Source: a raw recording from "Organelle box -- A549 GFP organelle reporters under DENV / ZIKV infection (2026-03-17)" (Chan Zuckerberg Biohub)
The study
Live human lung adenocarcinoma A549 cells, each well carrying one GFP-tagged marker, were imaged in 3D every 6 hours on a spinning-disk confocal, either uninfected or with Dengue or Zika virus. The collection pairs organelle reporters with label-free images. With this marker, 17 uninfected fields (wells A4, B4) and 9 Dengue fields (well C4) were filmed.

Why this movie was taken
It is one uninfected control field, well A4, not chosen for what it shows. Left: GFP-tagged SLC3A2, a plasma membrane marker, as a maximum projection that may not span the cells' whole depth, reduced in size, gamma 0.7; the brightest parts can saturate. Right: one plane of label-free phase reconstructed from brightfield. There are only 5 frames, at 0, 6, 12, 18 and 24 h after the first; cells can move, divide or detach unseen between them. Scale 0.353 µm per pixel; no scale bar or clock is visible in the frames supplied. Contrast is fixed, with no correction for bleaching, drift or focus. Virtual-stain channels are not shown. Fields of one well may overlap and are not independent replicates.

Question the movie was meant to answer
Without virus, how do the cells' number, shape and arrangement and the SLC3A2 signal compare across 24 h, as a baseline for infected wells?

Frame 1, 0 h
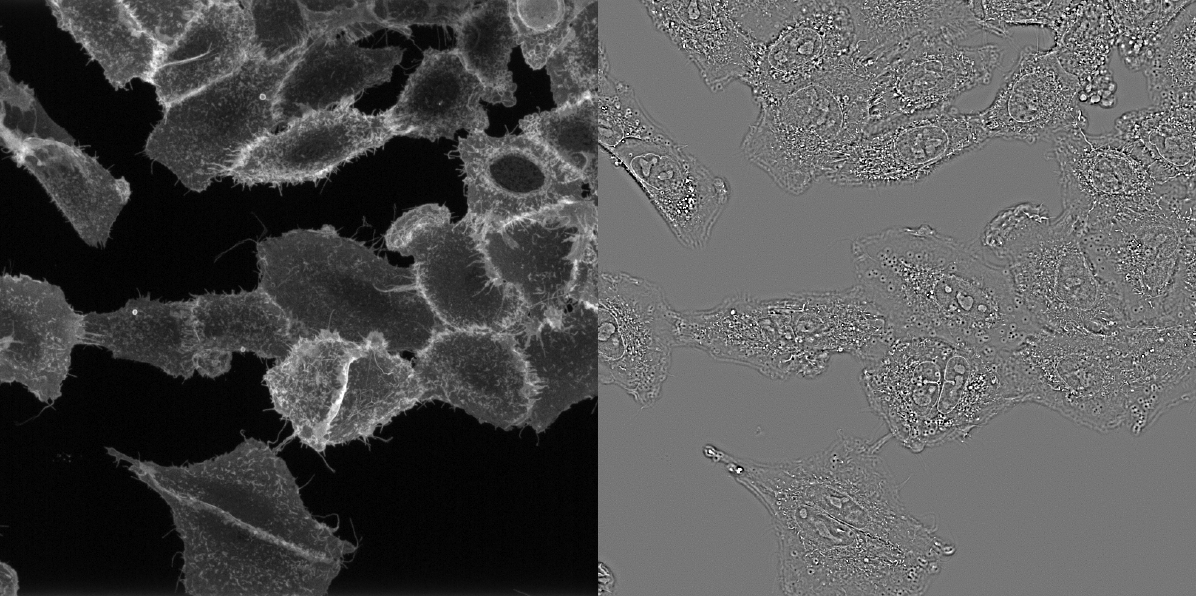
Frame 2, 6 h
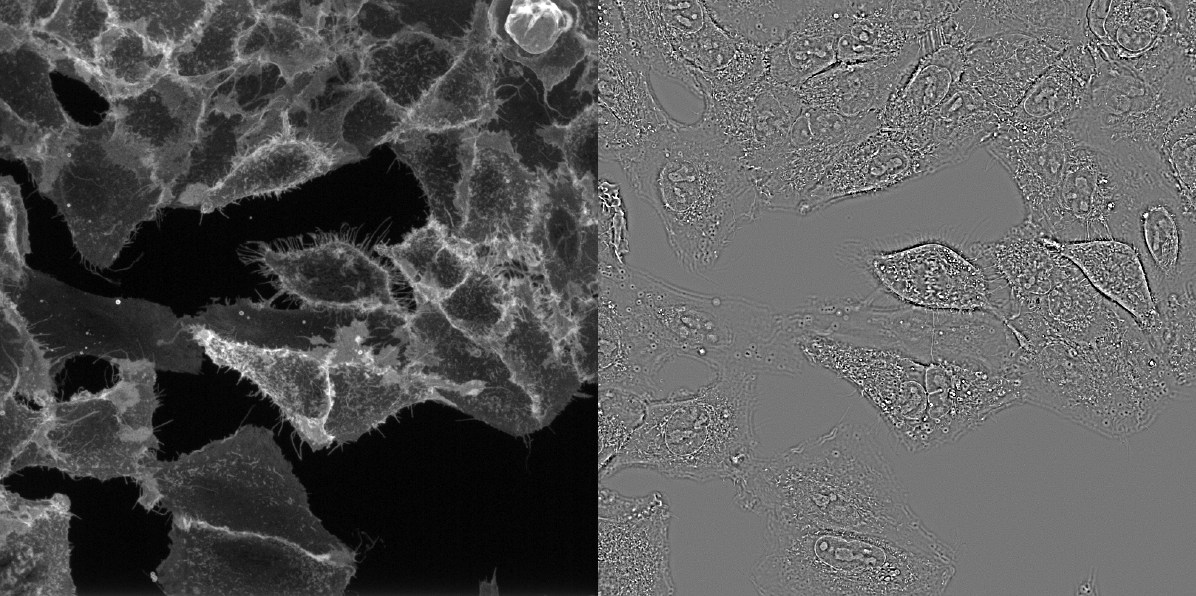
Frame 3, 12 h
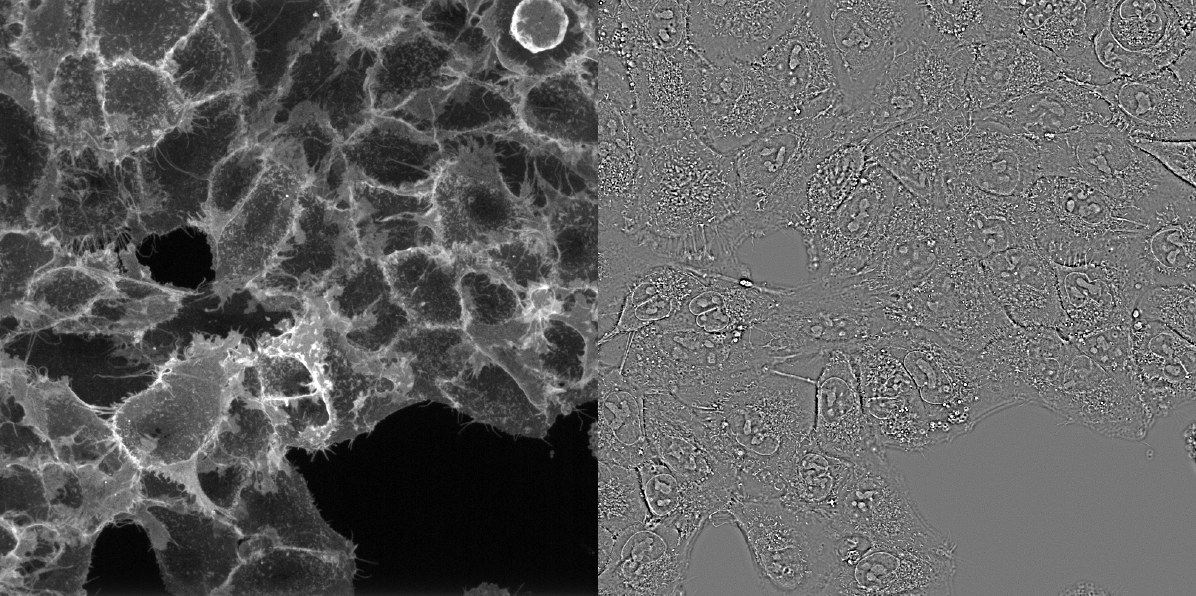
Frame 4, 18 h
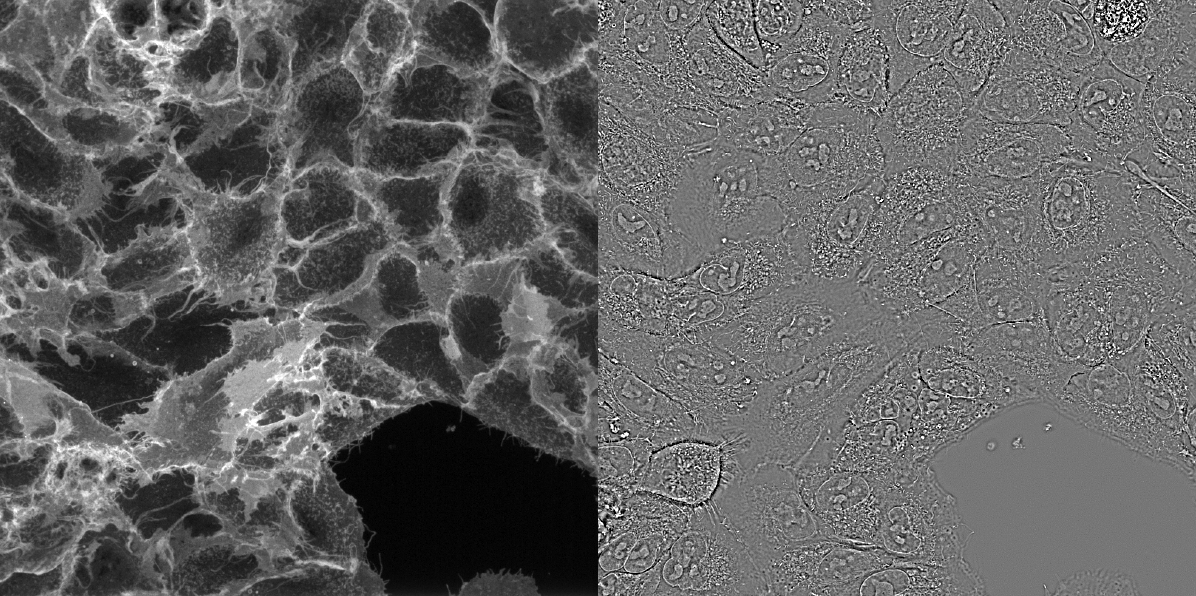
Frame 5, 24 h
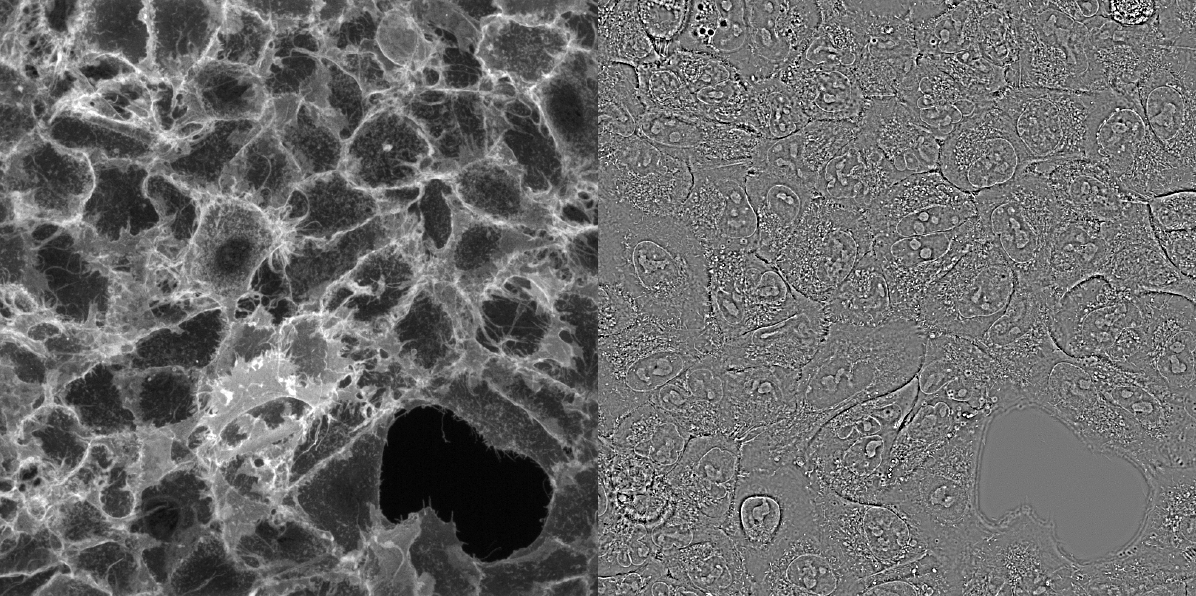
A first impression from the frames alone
The brightest SLC3A2 patch stays in nearly one place for 24 h, possibly a high-expressing lineage rather than only stacked membrane. Seen: a pair whose two cells are both unusually bright at 0 h is followed at about the same place by a bright wedge (6 h), cells with thick bright borders (12 h), a lacy bright mass (18 h) and a saturating plate (24 h). The flatter pair nearby is dim in both members. Inference: partners of probable sister pairs may share their SLC3A2 level, and the bright plate may descend from the bright pair. The notes explain the late brightness by membrane overlap. The continuity of place suggests heritable expression could add to it, which would mean that density-matched comparisons with infected wells also need to account for clonal variation.

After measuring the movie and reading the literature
Bright patch: overlapping sheets over fairly bright cells
In one uninfected field of lung cancer cells, a region stays bright for 24 hours: the cells there have brighter bodies than most others in every frame, but the very bright sheets seen later are probably overlapping membranes, and descent from one bright parent was not shown.

What cannot be tested comes first. With five frames six hours apart and one projection, descent, ownership of the late sheets and total GFP per cell are all out of reach.

Seen: one region of this uninfected A549 field stays bright in 5 of 5 frames, at the 91st-98th percentile of smoothed signal. It has the field's highest peak in only 3 of 5. The founding pair has brighter bodies than most: 41 and 37 of 41 body windows are dimmer at 0 h. The granular cells at the same place, re-identified by eye in phase, still exceed 71 and 71 of 84 windows at 12 h and 103 and 97 of 112 at 24 h. Against all cell pixels, the same bodies look ordinary by 12 h (0.94-0.96x), because edges and overlap raise that median. Among nearby windows at 24 h the lead is only 9 and 8 of 13.

The late sheets are another matter. They reach 0.52-0.56, about 2.5-3.5 times the bodies beside them, while those bodies do not brighten with time. Their sharp toothed edges and their position between a smooth cell and the granular cells suggest overlapping or apposed lamellae. I give 60% to overlap as the main cause of the sheets. Against it, the sum of two single-layer estimates, 0.44-0.46, is below the plate, and the place of the smooth cell was already 63% covered at 6 h, so its arrival from outside is not established.

The maximum projection could itself produce this result: it merges stacked membranes and may miss depth. Body windows chosen in an overlapped area may be raised by the same effect. Gamma was inverted before measuring; saturation is minor.

Other movies show that bright families are plausible. In 2 of 5, a bright spot looks like a family: uninfected1_1 and DENV_0, already present at the first frame, where whole cells remain 4.4-5.3x the median. Persistence of bright places appears in 6 of 6 movies (0.22-0.62, against 0.06 ± 0.15 between movies), which slow movement alone may give. Sister similarity was not tested; the pair's two members differ 1.6-fold.

The record says nothing on this. Inheritance of fluorescence level was tracked directly in PMC4274012. What would be left as new is a SLC3A2 instance, at 35%. The caution about rare bright families is sensible, but DENV_0 supports it better than this patch.

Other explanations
1. A high-expressing family explains most of the late patch, sheets included (about 25%). For: body ranks in 5 of 5 frames; granular, closely paired nuclei at this place in phase; clear families in 2 of 5 other movies. Against: bodies do not rise while sheets are 2.5-3.5 times brighter; two different-looking cell types (smooth and granular) border the plate; in DENV_0 a real family is bright over whole cells, 4.4-5.3x the median, unlike here.
2. Cell height, rounding or dense short protrusions raise the projected signal (about 10% as main cause; plausible contributor at 0 h). For: the pair is compact and rough at 0 h, the dim pair flat. Against: late sheets are flat and smooth.
3. Illumination, display or saturation (below 5%). Against: cross-movie null 0.06; fixed contrast; little saturation.
Slow movement in a filling sheet is not exclusive of these: it can keep any bright cell or overlap in place.

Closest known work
Nearest opened: PMC4274012 (passages). Time-lapse every 10 min over 3-4 cell cycles; high-expressing cells gave high-expressing lineages, low gave low, and the memory was lost with short-lived mRNA and protein. Same idea: daughters keep the mother's fluorescence. Differs: YFP/CFP transgenes, real tracking, no SLC3A2, no overlap confound. Left as new here: only a possible, unproven instance for SLC3A2-GFP.
PMC2958823 (passages): tagged endogenous proteins in H1299 lung cancer cells with sizeable cell-to-cell variability; different proteins, no lineage patch.
PMC9942930, PMC13307960 (openings only): heritable expression states. PMC6773781 (opening only): CD98hc in the cell cycle.
Ten searches found no paper on sister similarity of SLC3A2 or on overlap as a confound for it.

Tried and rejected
- 'The 12 h smooth cell fills ground mostly empty at 6 h': rejected, 63% already covered.
- 'Bodies fall to the field average': true against all cell pixels (0.94-0.96x at 12 h), but not against body windows (71 of 84 dimmer); the pixel median rises with edges and overlap, so the window measure is fairer.
- Low-quantile map: meant to resist overlap but the plate still ranks top (4.2x at 24 h), so it cannot separate overlap from expression. Granular-cell percentiles 0.98 and 0.88 (0 h), 0.65 and 0.72 (12 h), 0.89 and 0.67 (24 h).
- Sister pairs: ten box readings gave nine ratios of 1.0-1.6, including repeats of the same pair, and one of 2.2 where the box meets the saturated DENV_0 seam. No matched unrelated pairs were measured, so sister similarity is untested. The bright pair itself differs 1.6-fold at 0 h, against close similarity.
- Other hot spots often fade: in DENV_4 only 0.11 of the 0 h hot area stayed in the top 10% at 24 h (0.45 in the main movie).

